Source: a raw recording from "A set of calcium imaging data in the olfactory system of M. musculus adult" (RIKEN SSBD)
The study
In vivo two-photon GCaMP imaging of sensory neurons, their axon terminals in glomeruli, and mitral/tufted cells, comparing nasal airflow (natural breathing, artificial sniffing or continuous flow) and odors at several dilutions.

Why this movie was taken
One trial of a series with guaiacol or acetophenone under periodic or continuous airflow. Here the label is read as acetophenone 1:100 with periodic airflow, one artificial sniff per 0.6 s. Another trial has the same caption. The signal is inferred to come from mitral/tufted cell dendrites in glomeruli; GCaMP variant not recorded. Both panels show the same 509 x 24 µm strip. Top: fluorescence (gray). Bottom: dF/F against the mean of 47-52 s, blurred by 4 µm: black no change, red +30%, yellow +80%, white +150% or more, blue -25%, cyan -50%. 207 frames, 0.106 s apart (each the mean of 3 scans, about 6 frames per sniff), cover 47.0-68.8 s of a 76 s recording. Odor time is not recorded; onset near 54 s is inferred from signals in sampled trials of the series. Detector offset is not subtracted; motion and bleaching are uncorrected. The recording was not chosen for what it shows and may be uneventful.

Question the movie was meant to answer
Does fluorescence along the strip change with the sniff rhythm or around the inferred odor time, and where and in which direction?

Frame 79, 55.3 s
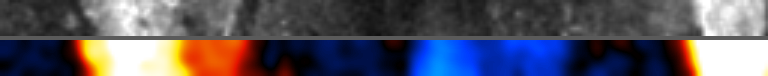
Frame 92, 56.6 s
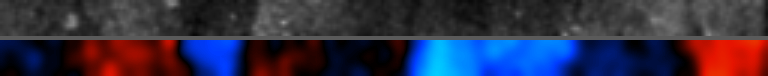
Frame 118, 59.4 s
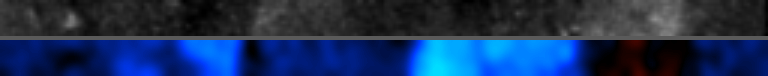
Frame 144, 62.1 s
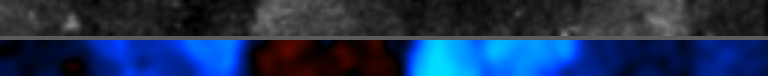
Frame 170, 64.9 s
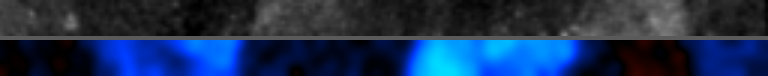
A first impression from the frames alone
Sniff-paced tufts fall silent within one sniff of the odor burst and stay flat for over 13 s, long after the burst and the probable odor period. Frames: the pair peaks at 54.6 s, misses its surge at 55.1-55.3 s, then holds about 43% and 35% below its own average to 68.8 s with no visible ripple. Neighbouring tissue keeps the 0.6 s rhythm, so airflow continues. Established: mitral/tufted suppression can come from lost sensory drive or from interneuron inhibition. Inference: the step-like onset and flat hold are unlike bleaching, and the duration is long for inhibition driven by a burst that ended near 57.6 s. Per the earlier notes, a second acetophenone trial repeats it, while guaiacol excites the same pair. Acetophenone may lastingly block an airflow-sensitive receptor or move these neurons into a silent state.

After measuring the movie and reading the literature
Odor silences sniff-driven glomeruli for many seconds
In both of two acetophenone trials, two patches of mouse smell-relay tissue that had pulsed with every artificial sniff lost their pulse within about one sniff and stayed quiet for the remaining 13 seconds, while three neighbouring patches kept pulsing; the cause was not tested.

The decisive tests cannot be run here: no movie shows sensory input, glutamate, inhibition, an odor-free trial or odor timing. The silence is seen; its cause is untested.

Before odor, two adjacent domains of mitral/tufted tufts pulse once per artificial sniff. In 2 of 2 acetophenone trials they give one last peak, 3-23% above their largest earlier sniff, miss the next surge, and fall below every earlier sample by 55.1-55.5 s. Their mean drops by 63-79% in the gray panel; the reader's 43% and 35% come from a panel that keeps the detector offset. After 62 s the sniff-period component is 0.6-1.4% of its former size, with P2 slightly above the null. Three neighbouring domains keep 76-182% of their rhythm, and structure does not shift, though the match is weakest in P2. Small patches give the same result in 233 of 240 cases, so averaging of opposite phases does not explain it. The floor is reached over 2-3 s, less step-like than stated, and the excerpt ends before any recovery.

The silence probably outlasts the odor, by about 6-8 s, but this is inferred. Guaiacol responses stop near 60.5 s; neighbours in the acetophenone trials change at times from 59.7 to 62.6 s.

Guaiacol raises the pair's rhythm and never silences it (0 of 4 trials). Silencing is not peculiar to the pair, however. Acetophenone also leaves its three strongly excited domains dim with 2-13% of their rhythm at 61-65 s, and guaiacol does the same to one domain, L1, which regains about a third by the end. Nor does excitation predict silence: 4 of 7 strongly excited domain-odor pairs go silent, but guaiacol leaves P1, P2 and, in part, E pulsing, while the pair is silenced by acetophenone almost without excitation.

I lean towards lost sensory drive (about 45%): tonic as well as pulsed signal disappears, and suppressed tufts usually have suppressed glutamate input, although in anesthetized mice suppressed calcium was the commoner. Selective lasting inhibition is nearly as likely (about 38%), since the pair falls while others are strongly excited. The rate of decline equals that of 12 earlier sniffs per trial and does not decide between them. Receptor antagonism remains open for the pair.

The nearest paper I opened, PMC13066794, shows long odor-specific inverted afterimages in mouse glomeruli, with acetophenone among the odors. What is left is narrow: loss of an airflow rhythm in two barely excited glomeruli that another odor boosts. The source, probably Iwata et al. 2017, could not be opened; the label Fig8-S8 suggests it plots these trials.

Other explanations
1. Long-lasting circuit inhibition of the tufts, about 38%. For: the pair falls with almost no excitation of its own, while three domains in the strip are strongly excited; PMC11908152 links stronger excitation to stronger suppression; PMC13066794 argues that simple sensory adaptation cannot explain post-odor inversion. Against: it must persist about 6-8 s past the inferred odor end, and A, B and D escape. Guaiacol also excites several domains without silencing the pair, but there the pair is itself excited, so this does not exclude selective inhibition. Untested: needs GABA antagonists or input imaging.

2. Intrinsic silence of mitral/tufted cells, about 8%. For: flat floor, gradual return of L1 after guaiacol. Against: the pair was hardly excited first. Untested.

3. Acetophenone remaining in the nose or line to the end of the file, about 7% as sole cause. For: no odor record, and the neighbours' changes do not agree on one offset time (59.7-62.6 s). Against: A and B ripple drop at 60.8-61.0 s in both trials.

4. Motion, focus, bleaching, airflow failure or display, about 2%. Against: zero-shift structure, neighbours' rhythm, repeat in trial 27. The weak P2 structure match (0.65-0.67) leaves a small doubt, though dimming alone lowers such a correlation.

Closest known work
Nearest: PMC13066794 (opened passages): two-photon imaging of mitral/tufted glomerular tufts in awake mice, acetophenone included; ON and OFF responses anticorrelated; odor information lasts 10-15 s after single presentations and up to 55 s with repeats. Same: odor-specific glomerular activity inverted long after odor. Differs: awake breathing, population statistics. Left as new, in the passages read: loss of an airflow-paced rhythm in identified glomeruli that were barely excited, with another odor raising the same rhythm.

PMC8059884 (opened passages): glutamate and calcium on tufts; adapting and suppressive responses, stronger adaptation at higher concentration. Differs: odor windows of a few seconds, no airflow rhythm after odor.

PMC4585128 (opened passages): 30 s odor lowers later odor responses for minutes, mainly peripherally. Differs: longer exposure, partial loss (70% of baseline at 1 min), tested with odor.

PMC7198493 (opened passages): sensory neurons silenced by depolarization after odor, cAMP or mechanical puffs, mainly without OMP. Differs: isolated neurons; wild type largely kept firing.

PMC11908152 (opened passages): suppression and non-monotonic responses at high concentration, explained by inhibition. Differs: no airflow rhythm test.

PMC7335155 (opened passages): widespread antagonism at sensory neurons, for odor mixtures, not odor against airflow.

PMC7378796 (opened passages): sniff-locking; no long odor-evoked silence found in passages read.

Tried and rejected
- My own earlier claim that silence follows strong engagement by the odor: withdrawn. 4 of 7 strongly excited domain-odor pairs go silent, and 2 of 9 others do.
- My own earlier claim of an odor end fixed at 60.5 s in the acetophenone trials: weakened; neighbours' largest changes range over 59.7-62.6 s.
- The reader's implied specificity to acetophenone: narrowed. The pair is silenced only with acetophenone, but L1 is silenced with guaiacol.
- Averaging: regional averages could cancel opposite phases inside a domain. Rejected for most of the area by 6 x 6 pixel patches: 233 of 240 are at or below 10%. Three-scan averaging samples each sniff 5-6 times, so a phase shift could not erase the rhythm.
- Projection and excerpting: no projection was described. The file ends at 68.8 s of 76 s, so recovery time is unknown and the '13 s' is a lower bound set by the excerpt.
- Display: gray values are clipped at black and white, so peaks in L1 and E may be underestimated, and clipping of dark pixels could trim a very small residual ripple. The injection test was added after display and does not cover this.
- Frozen or duplicate frames, field-wide drift, bleaching: rejected.
- The injection test is unreliable for L1 in trial 28 and for E.
- Trial order and recovery between trials: cannot be determined from file numbers.
- Source paper and high-concentration block: no exact match.

